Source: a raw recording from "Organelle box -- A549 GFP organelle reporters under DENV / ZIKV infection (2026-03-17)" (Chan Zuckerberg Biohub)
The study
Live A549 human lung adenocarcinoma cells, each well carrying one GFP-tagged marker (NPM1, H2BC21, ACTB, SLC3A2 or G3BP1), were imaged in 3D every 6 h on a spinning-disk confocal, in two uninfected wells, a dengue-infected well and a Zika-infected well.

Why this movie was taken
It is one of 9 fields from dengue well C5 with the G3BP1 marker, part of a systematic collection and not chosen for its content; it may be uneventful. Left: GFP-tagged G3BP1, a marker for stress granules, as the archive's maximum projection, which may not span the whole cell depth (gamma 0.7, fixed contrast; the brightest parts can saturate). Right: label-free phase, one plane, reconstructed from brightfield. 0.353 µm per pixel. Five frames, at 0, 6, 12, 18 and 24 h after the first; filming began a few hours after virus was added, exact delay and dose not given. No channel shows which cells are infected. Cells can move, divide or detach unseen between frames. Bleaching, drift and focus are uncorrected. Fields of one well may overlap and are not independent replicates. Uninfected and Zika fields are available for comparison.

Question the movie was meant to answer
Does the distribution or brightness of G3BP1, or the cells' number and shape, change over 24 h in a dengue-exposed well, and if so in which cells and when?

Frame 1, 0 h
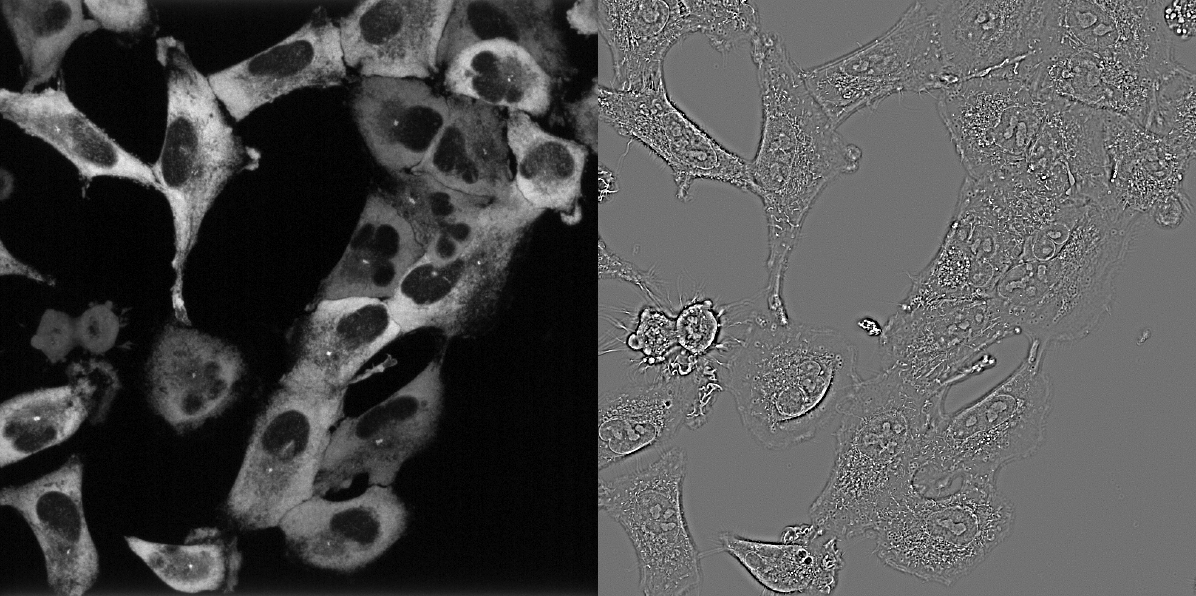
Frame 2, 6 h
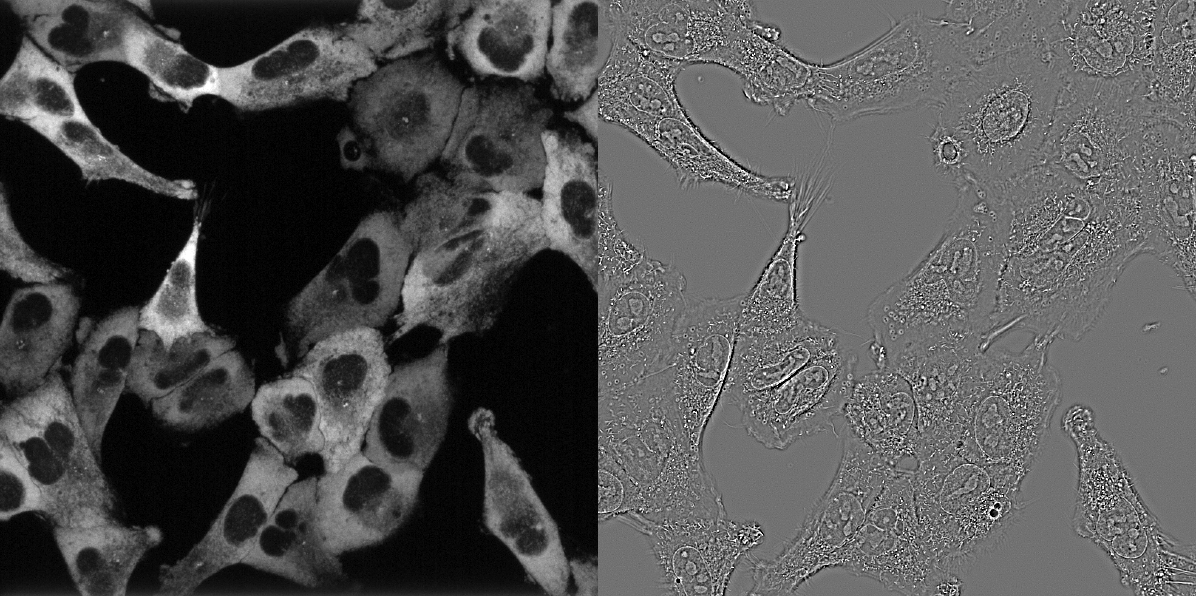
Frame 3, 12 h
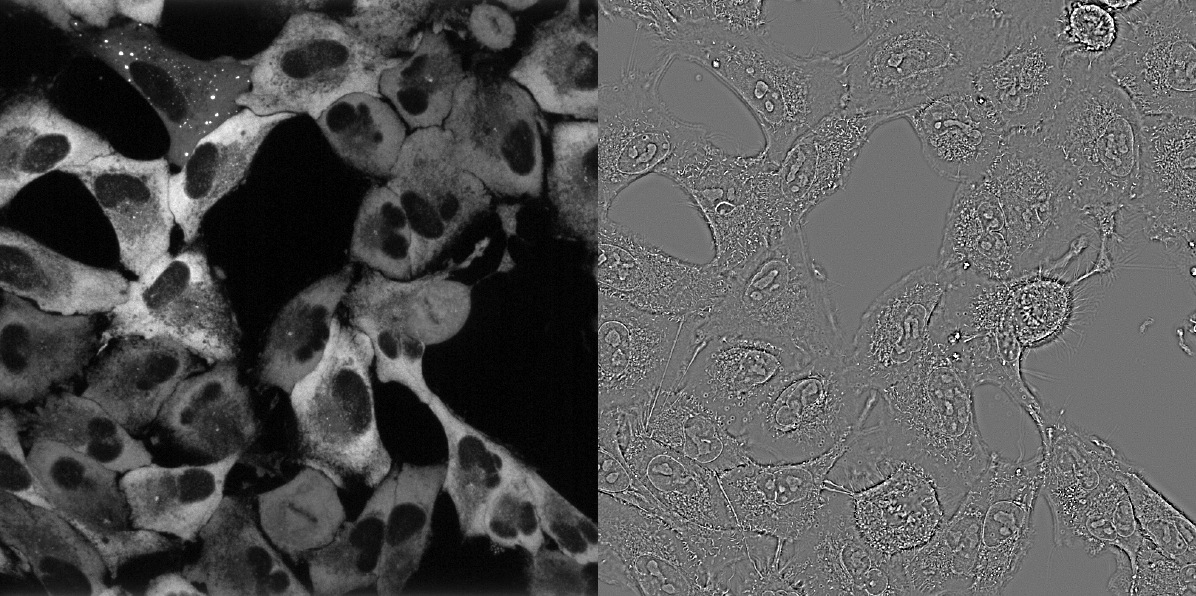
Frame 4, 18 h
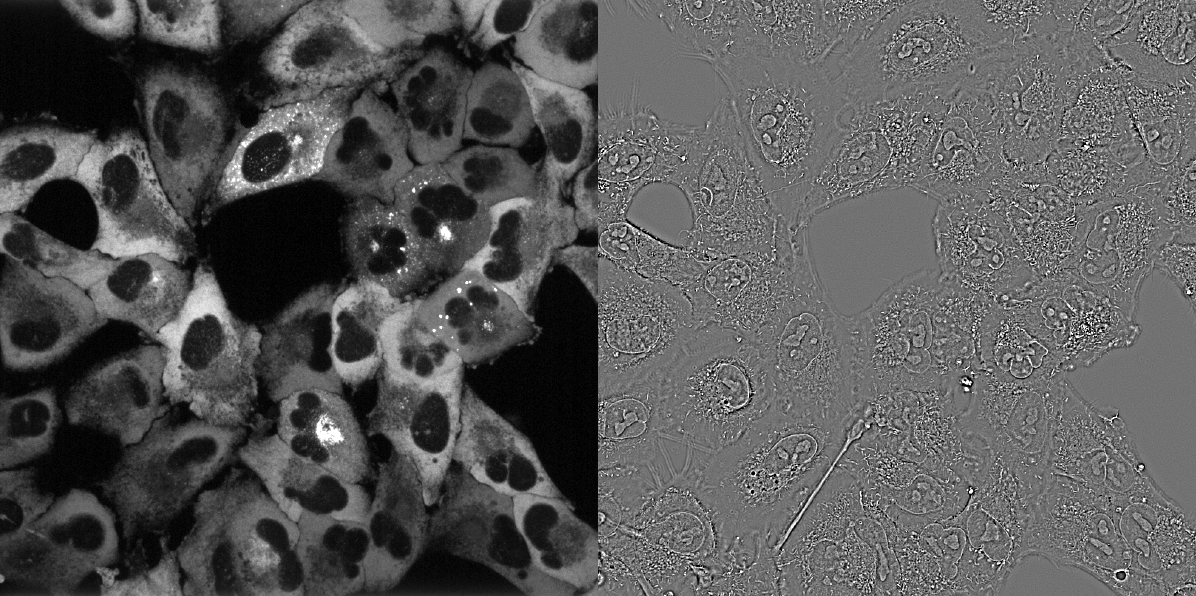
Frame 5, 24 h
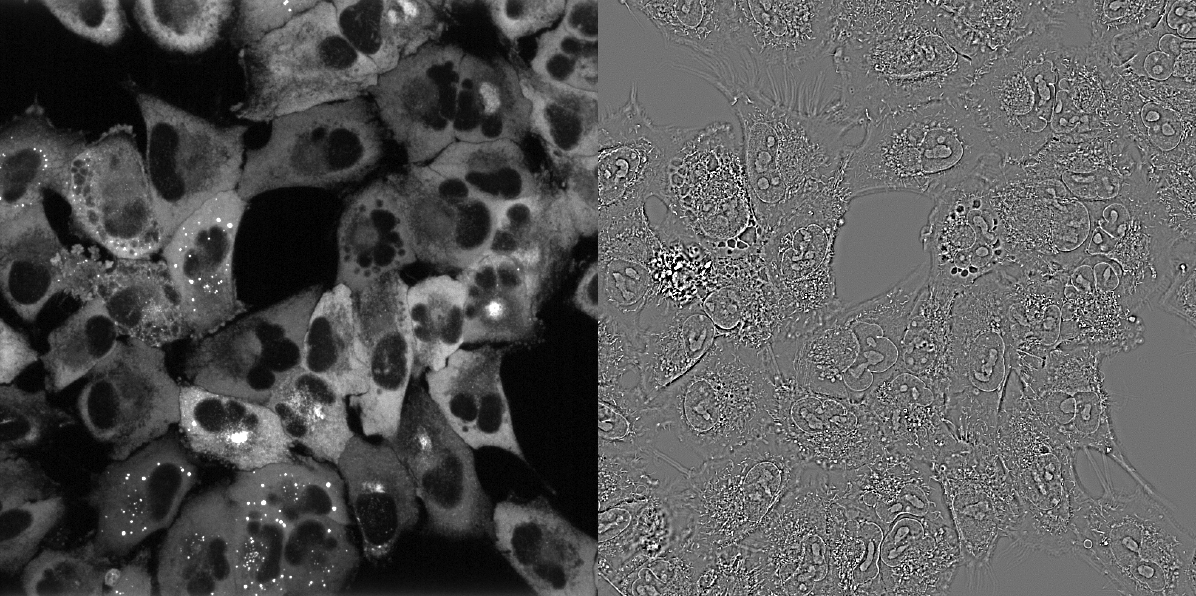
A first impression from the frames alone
Peripheral vacuoles may precede G3BP1 foci in the cell that becomes vacuolated. Seen: at 18 h a bright cell in this position has a string of small G3BP1-excluding holes along its margin and no clear scattered foci. A few similar tiny holes lie near the nucleus of the probable same cell at 12 h. At 24 h the cell here is packed with larger vacuoles around its rim and has bright specks in the cytoplasm, mainly along its lower edge. Inference: if it is one cell, vacuolation started before visible condensation, so foci may follow membrane damage or crowding here rather than cause it. This extends the notes, which reported vacuoles only at 24 h.

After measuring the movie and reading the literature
Small holes before vacuoles; no fixed order with specks
In a dengue-exposed well, one cell with a row of small clear holes at 18 h is probably the cell full of vacuoles with some bright G3BP1 specks at 24 h, but the only other cell followed through the change did the reverse, so which comes first, and whether one causes the other, remains open.

Tests needed to decide this could not be run: z-stacks, membrane or damage markers, and frames closer than 6 h. Tests that went against the reading: the target's large-hole score at 18 h (2) is inside the uninfected range (clusters up to 3), and by local prominence it already had 4 perinuclear specks at 12 h, before the holes. The main movie's large-hole density was 2.87 per 1,000 µm2 at 0 h and 2.67 at 24 h.

What is seen: at 18 h a bright cell at (121,187) has a margin row of small dark holes. Five sampled are 1.6-2.1 µm wide and 46-71% below the median shoulder, but only two exceed 3 noise SD against their weakest side. At 24 h a cell at (124,215) is packed with vacuoles in GFP and phase. Bright objects above twice its own level number 0, 0, 8 at 12, 18, 24 h, although at 1.75x there are 0, 7, 13. The 12 h holes are not confirmed.

It is probably one cell: a notch arc links 12 and 18 h, and its nucleus moves with its neighbour's from 18 to 24 h. But its nuclear area falls from 261 to 206 µm2, the vacuoles lie mainly on another part of the rim, and six hours are unseen. The maximum projection can show thin-margin gaps as holes or hide earlier ones. By 24 h the cell is dimmer, with relatively more nuclear signal.

The order is 1 of 2. A lobed-nucleus cell in the same movie has 0, 11, 0 bright objects: foci without obvious vacuoles at 18 h, vacuoles without foci at 24 h. A DENV_8 cell has both at 24 h, order unresolved. No cell-by-cell count was made elsewhere.

Vacuole-packed cells were seen in 3 of 3 other virus-exposed movies and 0 of 2 uninfected at 12-24 h, though small phase-dark vesicles occur in uninfected cells. Foci density at 24 h is 9-28 in four virus-exposed fields against 2.3 in two uninfected. Each virus has one well and infection per cell is unknown.

There is no source paper. The nearest paper opened, PMC6971992, covers Zika ER-derived vacuoles and paraptosis-like death; PMC8121593 reports dengue vacuolation in monocytes. PMC10686833 puts G3BP1 at damaged endolysosomes within minutes, beyond 6 h frames. What remains new is a sequence in two cells that disagree. Cause is untested. The ordinary reading is late cytopathic vacuolation with loosely timed condensation; interest is low.

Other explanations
A. The 18 h holes are ordinary vesicles, macropinosomes or gaps in a thin margin, unrelated to later vacuoles (0.30). For: 18 h large-hole score within control range, weak phase counterpart, different part of the rim, small round phase-dark vesicles also in uninfected cells. Against: no equally clear margin string found by eye in four uninfected frames at 18 and 24 h, unblinded.
B. Vacuolation or membrane damage causes the foci (0.05). For: compatible order in 1 of 2 cells. Against: reverse in 1 of 2; many foci cells without such vacuoles by eye, not counted; specks at 12 h by prominence. Untestable at 6 h: PMC10686833 reports minutes.
C. Tracking error between 18 and 24 h (0.15). For: nuclear area drops 261 to 206 µm2 and vacuoles lie elsewhere. Against: target and neighbour nuclei shift together.
D. Some 24 h specks are cytoplasm squeezed between vacuoles, not condensates (about 0.25 for some specks; overlaps the others). For: many lie between vacuoles. Against: peak 3.3 times the cell's own level.

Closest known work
Nearest opened: PMC6971992 (passages), a review citing time-lapse and EM work (Monel 2017, not opened) on ER-derived vacuoles and paraptosis-like death with Zika, and on stress-granule suppression. Same: late vacuolation in flavivirus-exposed cells. Differs: Zika, no per-cell order against G3BP1.
PMC8121593 (passages): dengue exposure vacuolates blood monocytes at 24 h, 82.5% against 24.1% mock; different cells, no G3BP1.
PMC7508361 (passages): Zika vacuolization in myoblasts; no G3BP1 order seen.
PMC10686833 (passages): stress granules at damaged endolysosomes in macrophages, G3BP1 detected before galectin-3; no flavivirus, minutes.
PMC6613768 and PMC5531678 (passages): Zika and stress granules; no match for 'vacuol' returned.
PMC3966871: search hit only, not opened.
Left as new: only a per-cell sequence in 2 cells, pointing in opposite directions.

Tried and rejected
First hole and foci run gave no output; rerun. The low-threshold hole detector fires about 30 per kµm2 in every well, noise-dominated, not used. Bright-cell detector fails its visible positive, not counted. Large-deep score detects the 24 h vacuoles but not the 18 h string above control, and gives a 6 h cluster of 5 in ZIKV_0. Raw foci ratios near edges were inflated and replaced.
Artefacts: a maximum projection can hide holes beneath cytoplasm at another depth (so their absence at 12 h, or in other cells, is weak), show gaps in a thin margin as holes, and put foci from another depth over vacuoles. The phase is one plane and can miss them. Five frames at 6 h can skip or merge steps; video compression and hand outlines add error. Saturation is at most 561 pixels per GFP frame; no repeated frame seen. No averaging over cells was used for the order. Last search refused, so the literature check is incomplete.

